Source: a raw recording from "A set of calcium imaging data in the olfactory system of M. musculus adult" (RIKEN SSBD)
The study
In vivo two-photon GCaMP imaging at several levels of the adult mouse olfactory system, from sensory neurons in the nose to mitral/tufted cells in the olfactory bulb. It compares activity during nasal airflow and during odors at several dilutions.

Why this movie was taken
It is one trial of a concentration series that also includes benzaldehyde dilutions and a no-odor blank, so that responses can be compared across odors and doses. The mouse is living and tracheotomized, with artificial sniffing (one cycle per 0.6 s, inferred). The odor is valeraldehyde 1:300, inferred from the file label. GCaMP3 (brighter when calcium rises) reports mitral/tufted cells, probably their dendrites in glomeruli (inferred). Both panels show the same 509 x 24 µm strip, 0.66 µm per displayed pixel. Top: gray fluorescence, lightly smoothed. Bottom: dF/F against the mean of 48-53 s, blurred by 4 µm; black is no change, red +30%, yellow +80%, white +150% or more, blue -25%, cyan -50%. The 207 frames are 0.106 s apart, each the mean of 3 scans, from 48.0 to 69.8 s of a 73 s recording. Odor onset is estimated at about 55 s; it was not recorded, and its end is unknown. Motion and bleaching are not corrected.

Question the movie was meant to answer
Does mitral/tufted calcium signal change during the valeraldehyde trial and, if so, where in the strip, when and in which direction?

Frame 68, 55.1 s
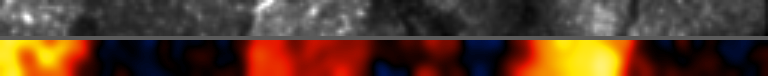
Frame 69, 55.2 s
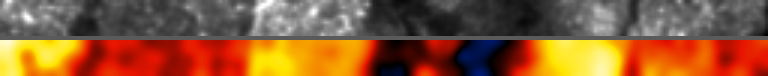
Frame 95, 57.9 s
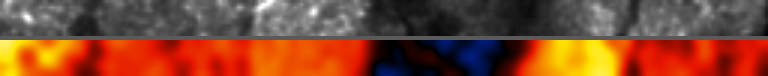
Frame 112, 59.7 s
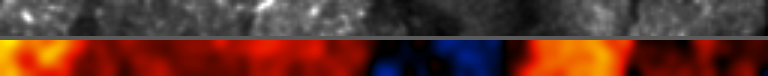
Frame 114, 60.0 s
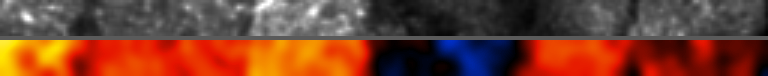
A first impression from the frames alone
A border structure responds with the opposite sign to its neighbours: low during odor, high while the central tufts are suppressed. The notes do not describe this. Seen: from about 55.1 to 57.3 s a small area just outside the central patch stays below baseline while the adjacent tufts are at their most excited. From about 62.3 to 67.9 s a triangular focus at nearly the same border rises clearly above baseline while the central tufts are 15-25% below rest, and it fades as they recover. The raw fluorescence there also looks brighter near 62.9-64.3 s. Inference: this could be a juxtaglomerular (for example external tufted) cell or a dendrite of another glomerulus, inhibited while the central glomerulus is active and released or rebounding afterwards. A local focus change that moves a structure into the plane is the main alternative, because the near-end bright spot changes at about the same time. The early low and late high may also be two adjacent structures.

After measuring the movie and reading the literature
A border spot dips and rebounds, even blank
A small spot beside a smell-processing unit in one mouse's olfactory bulb dimmed during the stimulus and overshot afterwards in 3 of 5 trials, including a nominal no-odor trial, but brightened with its neighbour at two stronger benzaldehyde doses, so it is not simply its neighbour's mirror image.

First, what could not be tested: there is no z-stack, stimulus trace, cell label, or repeat of any one odor or of the blank, and all five trials come from one strip in one mouse. Mechanism and cell type are therefore inference.

The spot is real. Just outside the central tuft patch, on the lower edge of the strip, lies a dim, textured structure about 10 µm long. While valeraldehyde drives the central patch up by about 80%, this structure falls 14% and stays low to about 61 s. It then climbs to about 20% above rest while the patch sits 23-37% below its own baseline. Drop and rise occur in the same pixels, and no other place in the strip met the same criterion in this trial.

It behaves like calcium in neurites. Its texture hardly changes, a dim neighbour does not follow it, and the local shift is at most a quarter pixel, whereas even a full pixel could not produce the rise. Its sniff modulation shrinks in the dip and more than doubles in the rebound. A slow depth change is unlikely but not excluded.

The other trials change the meaning. Dip and rebound occur in 3 of 5 trials: valeraldehyde, the weakest benzaldehyde dose (-18%, +38%) and the nominal blank (-21%, +18%). In the blank the central patch rises only about 5% and is never suppressed. At the weakest dose the patch dips and rebounds too. At the two stronger doses the spot rises with the patch, with its own local maximum, so scattered light is not the whole cause, though it lies partly beyond the strip edge there. The opposite sign in both phases holds in 1 of 5 trials. Release from the central glomerulus's inhibition is thus not supported as the sole cause. Some coupling is not excluded: correlations were also negative during the blank (-0.44) and after benzaldehyde 1:900 (-0.53).

The best reading is an element of another unit, active with each sniff, that loses drive or is inhibited in the stimulus period and rebounds at its end. The blank is not a null event: other patches also change, by 5-23%. Solvent, residual odor or a flow change could each act, and the record does not say.

The nearest paper is PMC3578271: tonically active, odor-inhibited, rebounding juxtaglomerular neurons within about 20 µm of glomerular borders. Glomeruli suppressed at low and excited at high concentration are also known (PMC11908152). The source paper could not be found. What is left as new is one blank-evoked dip and rebound.

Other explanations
1. Depth change brings a structure into plane: about 7%. For: no z-stack, so the decisive test could not be run; the near-end spot ends 41% low. Against: texture correlation 0.98-0.99 (Val), 0.96-0.995 (blank), 0.97-0.995 (Bz 1:8100), a steady neighbouring spot, sniff rhythm, stimulus timing in 3 of 5 trials.
2. In-plane drift: about 3%. For: in blank and Bz 1:8100 the ROI touches the edge, and a 0.25 px y shift would give about -5 to -7% or +3%; best fits there reach -0.25 px. Against: observed changes are -21/+18% and -18/+38%.
3. The central patch directly inhibits and releases the focus, as the sole cause: about 10%. For: r -0.84 after Val. Against: the other trials, as above.
4. Early low and late high are two adjacent structures: about 3%. Against: identical rows and columns.
5. Scattered light: about 2% for dip and rebound. It adds to the Bz 1:900 and 1:100 rises (flank +29%, +66%) but leaves the local maximum there unexplained.
6. Bleaching, averaging or display scaling: about 1%. The movie averages 3 scans, is smoothed and has a dF/F panel; these blur and rescale but cannot create a local two-way change seen in the gray panel. The unknown detector offset makes percentages approximate.

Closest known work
NEAREST: PMC3578271 (opened at passages), in vivo two-photon imaging of mouse juxtaglomerular neurons. Same: continuously active INHIBITED cells lose calcium and firing during odor, 4 of 7 rebound above the prestimulus rate, rebound size varies by trial, and 80% lie within 20 µm of a glomerular border. Differs: OGB-1/Fura dye rather than GCaMP3 in mitral/tufted cells; those cells cluster around inhibited glomeruli, whereas the patch here is excited by valeraldehyde. Left as new: only the same dip and rebound in a nominal blank (1 trial) and the turn to a rise at two benzaldehyde doses; I found no blank-evoked dip in the passages read.
PMC11908152 (opened at passages), mitral/tufted glomeruli in awake mice; 92 of 915 are decreasing-increasing, suppressed at low and excited at high concentration. Same: resembles the focus over the three benzaldehyde doses. Differs: whole glomeruli; no offset rebound or blank response in the passages read.
PMC6397952 (not opened, abstract only): on- and off-like concentration-change cells in the bulb.
PMC3610170, PMC6597857 and PMC4219419 (not opened): inhalation-linked and varied mitral/tufted activity.

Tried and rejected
- Wide-window phase correlation: x shifts of 0.5-3 px, and jumps of about 40 px in Bz 1:100, follow response changes and were replaced by a local gain-free fit.
- Trial-to-trial registration: baselines correlate only 0.63-0.81 with y offsets up to 2.15 px. ROIs were moved down per trial; in Bz 1:900 and 1:100 the focus is cut by the strip edge, and Bz 1:100 has the lowest texture correlation (0.92-0.96), so these two trials are weaker.
- "Only place in the strip" holds for Val and blank (1 site each) but not for Bz 1:8100, where the central patch and another patch also dip and rebound (3 sites).
- In the blank, rows 5-8 above the focus also dip and rebound (7-12%), so it is less sharply local there.
- Sniff phase lag to the patch (0.08 rad at baseline, 1.24 rad after Val) was not interpreted: too few samples per cycle.
- Bz 1:100 baseline sniff rhythm in the subtracted trace was not significant (p 0.43).
- Block z values come from few blocks and are descriptive.
- Not possible: z-stack, stimulus or airflow trace, cell labelling, repeats in other mice (none supplied).

